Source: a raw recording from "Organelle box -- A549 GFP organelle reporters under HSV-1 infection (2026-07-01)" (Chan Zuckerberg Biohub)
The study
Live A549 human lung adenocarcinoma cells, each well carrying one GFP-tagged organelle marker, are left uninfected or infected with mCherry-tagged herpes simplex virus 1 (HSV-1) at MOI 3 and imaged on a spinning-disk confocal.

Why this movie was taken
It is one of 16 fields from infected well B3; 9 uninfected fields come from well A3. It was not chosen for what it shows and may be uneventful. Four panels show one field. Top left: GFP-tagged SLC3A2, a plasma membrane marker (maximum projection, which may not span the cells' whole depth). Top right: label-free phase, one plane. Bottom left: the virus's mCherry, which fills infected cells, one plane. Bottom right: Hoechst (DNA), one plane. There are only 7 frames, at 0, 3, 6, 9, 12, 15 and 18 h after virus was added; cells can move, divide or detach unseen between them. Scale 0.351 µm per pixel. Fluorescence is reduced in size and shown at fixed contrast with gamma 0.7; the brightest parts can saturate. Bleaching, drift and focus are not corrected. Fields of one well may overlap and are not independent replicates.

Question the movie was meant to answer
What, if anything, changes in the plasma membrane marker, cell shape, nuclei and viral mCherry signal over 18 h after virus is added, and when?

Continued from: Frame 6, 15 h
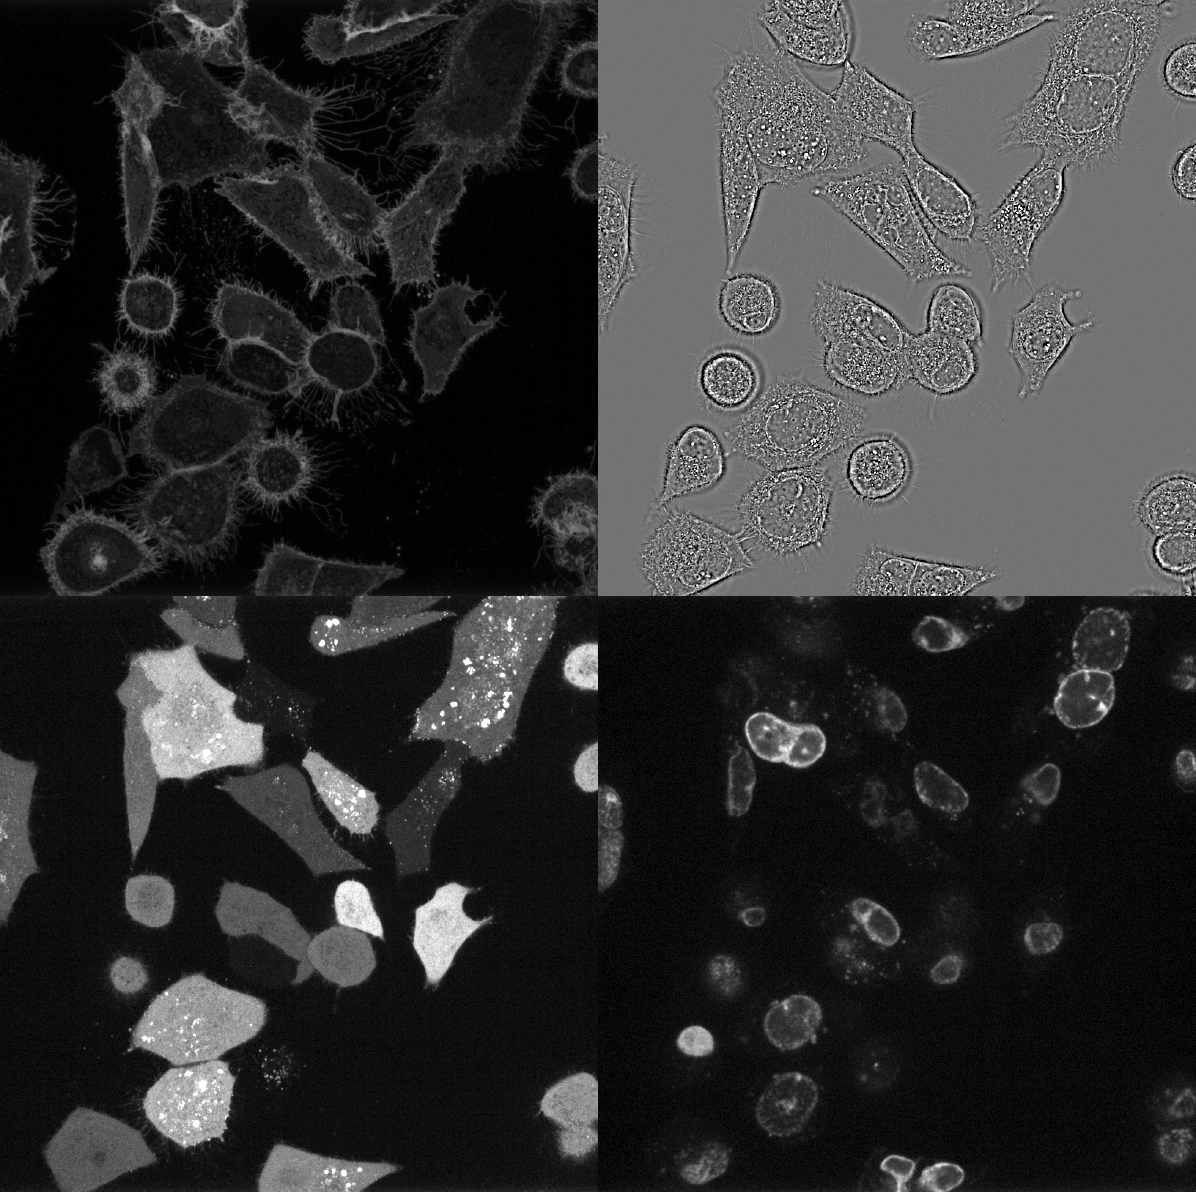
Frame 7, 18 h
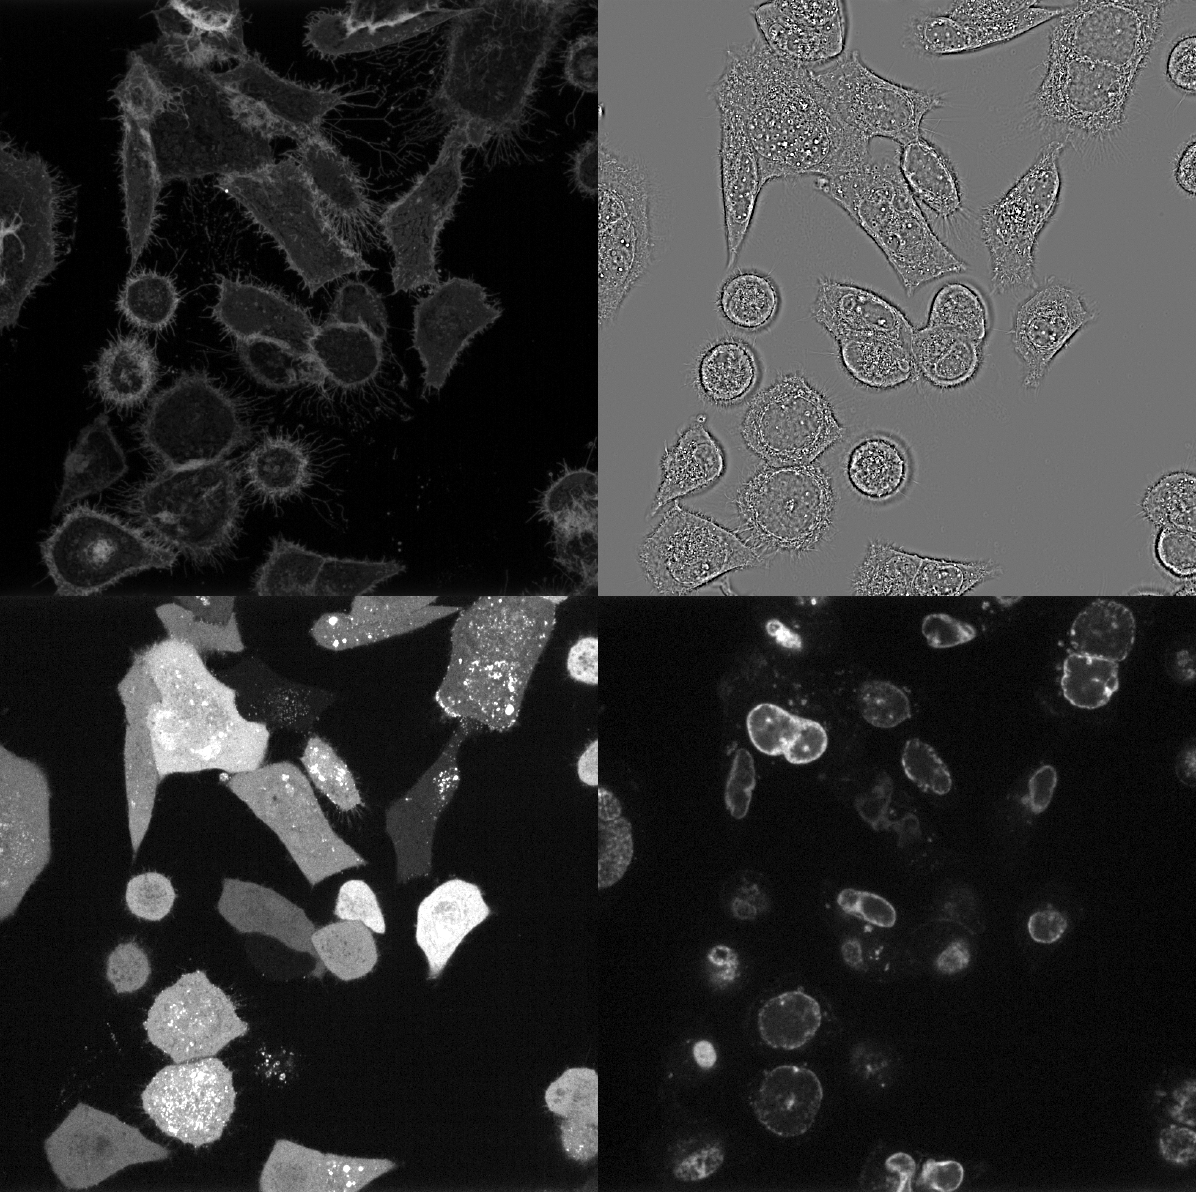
Infected cells keep accumulating viral product without obvious lysis. The diffuse mCherry has risen most clearly in the central cell with the lobed nucleus and in several round cells, while the round cell that was positive by 6 h has stayed level since 9 h; retention of diffuse signal suggests their membranes are still largely intact. The two touching cells at the lower left have contracted into rounder bodies fringed with fine projections. Their nuclei have thin, beaded chromatin rims around dim interiors and cross-sections about 15 to 35% larger than at 15 h, consistent with advanced replication compartments; in other cells, nuclear volume also grows late in HSV-1 infection (PMC6832731). In the large upper-right cell, the lower nucleus has lost its smooth outline, perhaps from lamina weakening or a focus shift, and mCherry puncta crowd toward an edge that has pulled in.

Rounding is not the only outcome: the left-edge cell has spread further. The lagging round cell still has puncta but little diffuse signal, keeping uptake plausible.

The mCherry-negative teardrop cell has stayed smooth, but its nucleus is small and compact again. Its nuclear size has swung rather than shrunk steadily, so a slow death is possible but not shown. SLC3A2 still outlines cells at about half its 0 h level or less, so infection has both reshaped the membrane and reduced its marker.

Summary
HSV-1 delivers its genome to the nucleus, where replication compartments push host chromatin aside (known from other work, PMC6832731); the mCherry reports viral gene expression. At 0 h the A549 cells formed a flat island, with SLC3A2 at contacts and free edges. By 3 h some edge cells had retracted, with no detectable mCherry. By 6 h four or five cells clearly expressed mCherry, some nuclei had bright chromatin rims around dark interiors, retraction had opened gaps across the island, and SLC3A2 had begun to dim. By 9 h about 20 cells were positive and two neighbours had probably fused; by 12 h nearly all cells were positive. mCherry then kept building in most cells to 18 h, with bright puncta in many, while more nuclei developed thin, beaded chromatin rims and some enlarged. Reduced adhesion and actomyosin contraction probably drove the shape change; in other cells, HSV-1's vhs lowers many integrin-adhesion proteins by 8 h (PMC7925104). Yet it was not one-way: some infected cells respread at 15 h. Retained diffuse mCherry argues against widespread lysis.

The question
The movie answers this partly. Cell shape changes first (3 h, widespread by 6 to 9 h). Viral mCherry and chromatin margination are both visible by 6 h and spread by 9 h; mCherry continues rising to 18 h. SLC3A2 is redistributed as contacts break and cells round, and its signal within cells falls by about 40% by 6 h and to less than half by 12 h, then levels off. Two other infected fields followed the same course. Two uninfected fields kept spreading, gained nuclei, made no mCherry and kept their SLC3A2 level through 18 h. Widespread retraction and SLC3A2 loss therefore go with infection, and bleaching is unlikely to explain the dimming. Reduced synthesis, removal and membrane missed by the projection remain unseparated. Only one well per condition was compared, three-hour gaps blur the order of events, single-plane Hoechst loses nuclei that lift out of focus, and the few cells retracted at 3 h cannot be attributed firmly to virus.

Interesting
1. Two neighbouring upper-right cells, divided by a bright SLC3A2 border at 6 h, share one evenly mCherry-filled cytoplasm with two nuclei from 9 h, with no border between them. Virus-induced fusion is the best explanation; cell overlap is less likely. Confidence: moderate. Test: z-stacks every few minutes, mixed cytoplasmic dyes, and a gB- or gH-blocking antibody.

2. The large upper-left cell's single oval nucleus became folded at 6 h and two abutting lobes by 9 h, persisting to 18 h. Lamina weakening or cytoskeletal force might deform it. Confidence: high for the shape change, low for the cause. Test: lamin and ICP8 imaging, with cytoskeletal inhibitors.

3. The mCherry-negative lower-left cell blebbed at 3 and 6 h, smoothed at 9 h, blebbed at 12 h and smoothed again, while its nucleus shrank, swelled and shrank. It may be a stressed or abortively infected cell. Confidence: high for the reversals, low for the cause. Test: frames every few minutes with a caspase reporter and ICP4 staining afterwards.

4. One lower-central round cell holds mCherry puncta with little diffuse signal at 15 and 18 h, suggesting uptake of neighbours' material or weak expression. Confidence: low. Test: lysosome labelling, and co-culture of infected cells with dye-marked uninfected cells plus an entry or replication block.

